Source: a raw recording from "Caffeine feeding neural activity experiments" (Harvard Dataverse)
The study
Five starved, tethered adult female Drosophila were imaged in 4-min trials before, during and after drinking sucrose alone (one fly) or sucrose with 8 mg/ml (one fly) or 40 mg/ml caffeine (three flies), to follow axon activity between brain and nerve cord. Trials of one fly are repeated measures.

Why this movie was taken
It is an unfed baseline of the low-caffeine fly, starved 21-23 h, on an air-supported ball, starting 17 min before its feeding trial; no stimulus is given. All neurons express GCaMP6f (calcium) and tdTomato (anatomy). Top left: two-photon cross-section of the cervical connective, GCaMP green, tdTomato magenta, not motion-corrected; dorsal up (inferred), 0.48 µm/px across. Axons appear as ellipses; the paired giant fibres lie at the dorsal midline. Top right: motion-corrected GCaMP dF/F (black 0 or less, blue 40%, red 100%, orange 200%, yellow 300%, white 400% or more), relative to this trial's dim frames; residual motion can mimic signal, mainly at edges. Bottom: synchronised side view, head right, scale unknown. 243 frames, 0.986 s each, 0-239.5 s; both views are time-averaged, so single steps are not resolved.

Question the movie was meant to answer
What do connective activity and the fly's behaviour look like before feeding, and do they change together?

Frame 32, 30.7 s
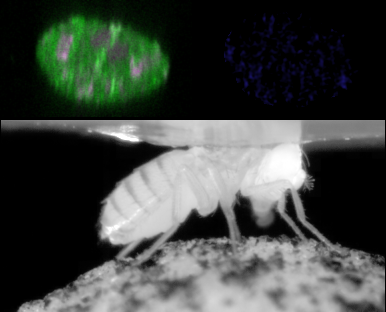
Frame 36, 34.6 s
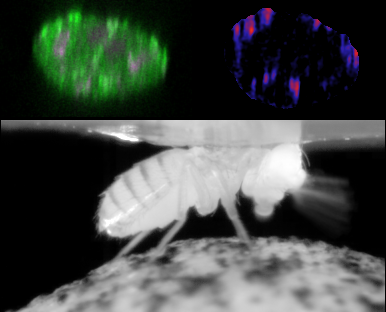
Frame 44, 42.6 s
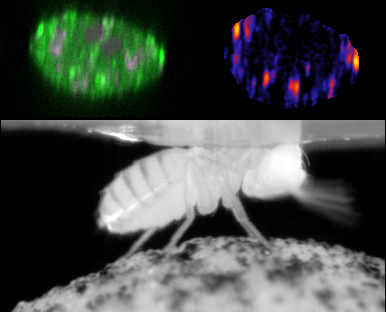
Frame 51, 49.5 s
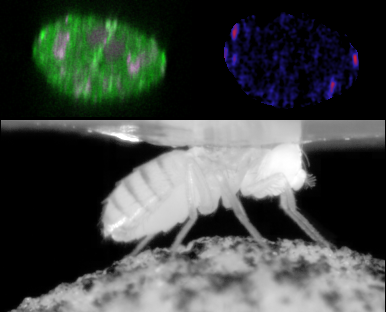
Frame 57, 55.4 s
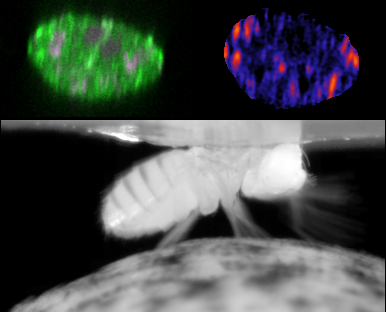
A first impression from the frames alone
A bilateral axon set fires in recurring bursts while the fly stands, with no visible cause. In the frames, both sides brighten together at about 14-16, 93-96, 101, 109, 139, 152, 162, 184, 193-200, 225 and 238 s, with compact bright GCaMP profiles. The legs are planted and the proboscis is out in both active and silent periods. The note correlation between sides is 0.8 in standing frames. Ascending neurons for rest and for trains of proboscis extension are known in other flies. My inference is that these axons carry a slow body or gut signal, or a tally of small extensions. It matters because a slow ascending signal in a hungry fly could change after feeding.

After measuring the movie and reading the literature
Paired nerve-fibre bursts in a standing fly
While one hungry fly stood, a few nerve fibres on the upper edge of its neck nerve cord brightened together 13 times, and only one of those bursts peaked when the mouthparts were moving most.

The test that most limits this finding came out against it: in the standing fly the whole connective dims slightly when the proboscis region moves, with the same rank correlation as the axons of interest (-0.44 against -0.43). The movement dependence also fails to repeat in the one other movie where it could be tested. What follows is therefore about one trial of one fly.

The bursts themselves are real. A left doublet and right-hand profiles on the dorsal rim brighten together for a few seconds, 13 times in standing frames. Main left and right sites correlate at 0.82, against a shifted-data maximum of 0.37. GCaMP rises 1.6-1.7-fold while tdTomato stays within 6%. The reader's sighting, times and correlation hold. The mirror claim is weaker: the left site's mirror image misses the right site by 24-28 px.

The statement that active and silent periods look alike does not hold. Only 1 of 13 peaks falls in the third of frames with most proboscis-region motion, where 3.9 are expected (p 0.03); 6% of such frames are active, against 57% of the stillest. The relation survives subtraction of the connective mean and a green/red/reference ratio, but it is clear in only 2 of 4 standing segments. It argues against a tally of small extensions, which should rise in proboscis trains as in the known PE-ascending neurons (PMC10076225). It fits better with rest-active axons, reported for ascending lines in that paper and for a very small fraction of descending axons (PMC9605690).

A plain rest code is not established. Activity comes in irregular bursts within rest, some still frames are silent, moderate activity occurs in walking and grooming, and grooming pauses show no significant rise. Movement predicts little across segments (R2 0.02), and left and right stay correlated at 0.73 without it. Cause, direction and cell type are untested.

Could processing have made it? Averaging 16 scans hides single movements and faster lags; the dF/F display clips at zero and depends on dim-frame F0; residual motion affects edges, where these sites lie. These could contribute to the movement relation, but hardly to compact GCaMP-only rises seen in raw and corrected views. The proboscis measure is a blurred region change, not tracked extension.

One of five other movies shows co-bursting while standing, one does not, and three could not test it. The source paper's caption suggests mean non-locomotor maps that could include these axons; no burst timing appears in the passages read. I class it as a new case of a known kind. Full-rate proboscis tracking across all trials with labelled rest-AN lines would decide.

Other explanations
1. Tally of small proboscis extensions (reader): about 5%. Predicts activity rising in proboscis trains; the sign is opposite.
2. Slow gut, crop, heart or internal-state signal, including surface neurosecretory axons: about 18%. Fits timing that movement does not explain; no gut view, no regular period, no direct support.
3. Shared brightness, focus or brain-state change coupled to motion accounts for the stillness dependence, the bursts themselves being real and unrelated to stillness: about 22%. For: global and reference signals fall equally, and vertical displacement correlates at -0.31. Against: survives global subtraction and ratio.
4. Bursts wholly a motion or edge artefact: about 3%. tdTomato is flat; displacement does not predict them (R2 -0.01).
5. Posture or muscle-tone axons, or unseen limbs or neck: about 7%; one side view, not testable.

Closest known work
NEAREST: PMC10076225 (Chen et al. 2023, opened in passages): ascending axons imaged in the same connective; SS27485 'rest ANs' active at rest; SS31232 PE-ANs ramp over trains of proboscis extensions. Same: rest-related connective axons. Differs: labelled lines; PE-ANs have the opposite sign. Left as new: irregular synchronous bursts within rest, rarer during proboscis movement, in a dorsal-rim set; not found in the passages read.
PMC9605690 (Braun et al. 2022, opened in passages): a very small fraction of descending axons encode resting; state-level, descending only.
PMC9411199 (opened): source.
PMC10168698 (abstract only): serotonergic neurons inhibited during walk. PMC11446846 (abstract only): halting circuits; leads only.

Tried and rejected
Proboscis tally (wrong sign). Whole-burst displacement artefact (flat tdTomato). Regular rhythm (none). Mirror pairing of L and R (24-28 px miss). Grooming pauses: r -0.22, null -0.29 to 0.35. Specificity of the stillness relation in pixels looked good (L 1.6th, R 3.6th percentile for dF/F), but regional means fall with motion equally, so specificity is not claimed. Fly 2: 0% of frames >15% in its proboscis train against 8% elsewhere, too few to tell; raw green there co-varies with tdTomato (r 0.51-0.81), so that repeat rests on compact motion-corrected dF/F spots. Proboscis tip tracker gave NaN correlations, not used.

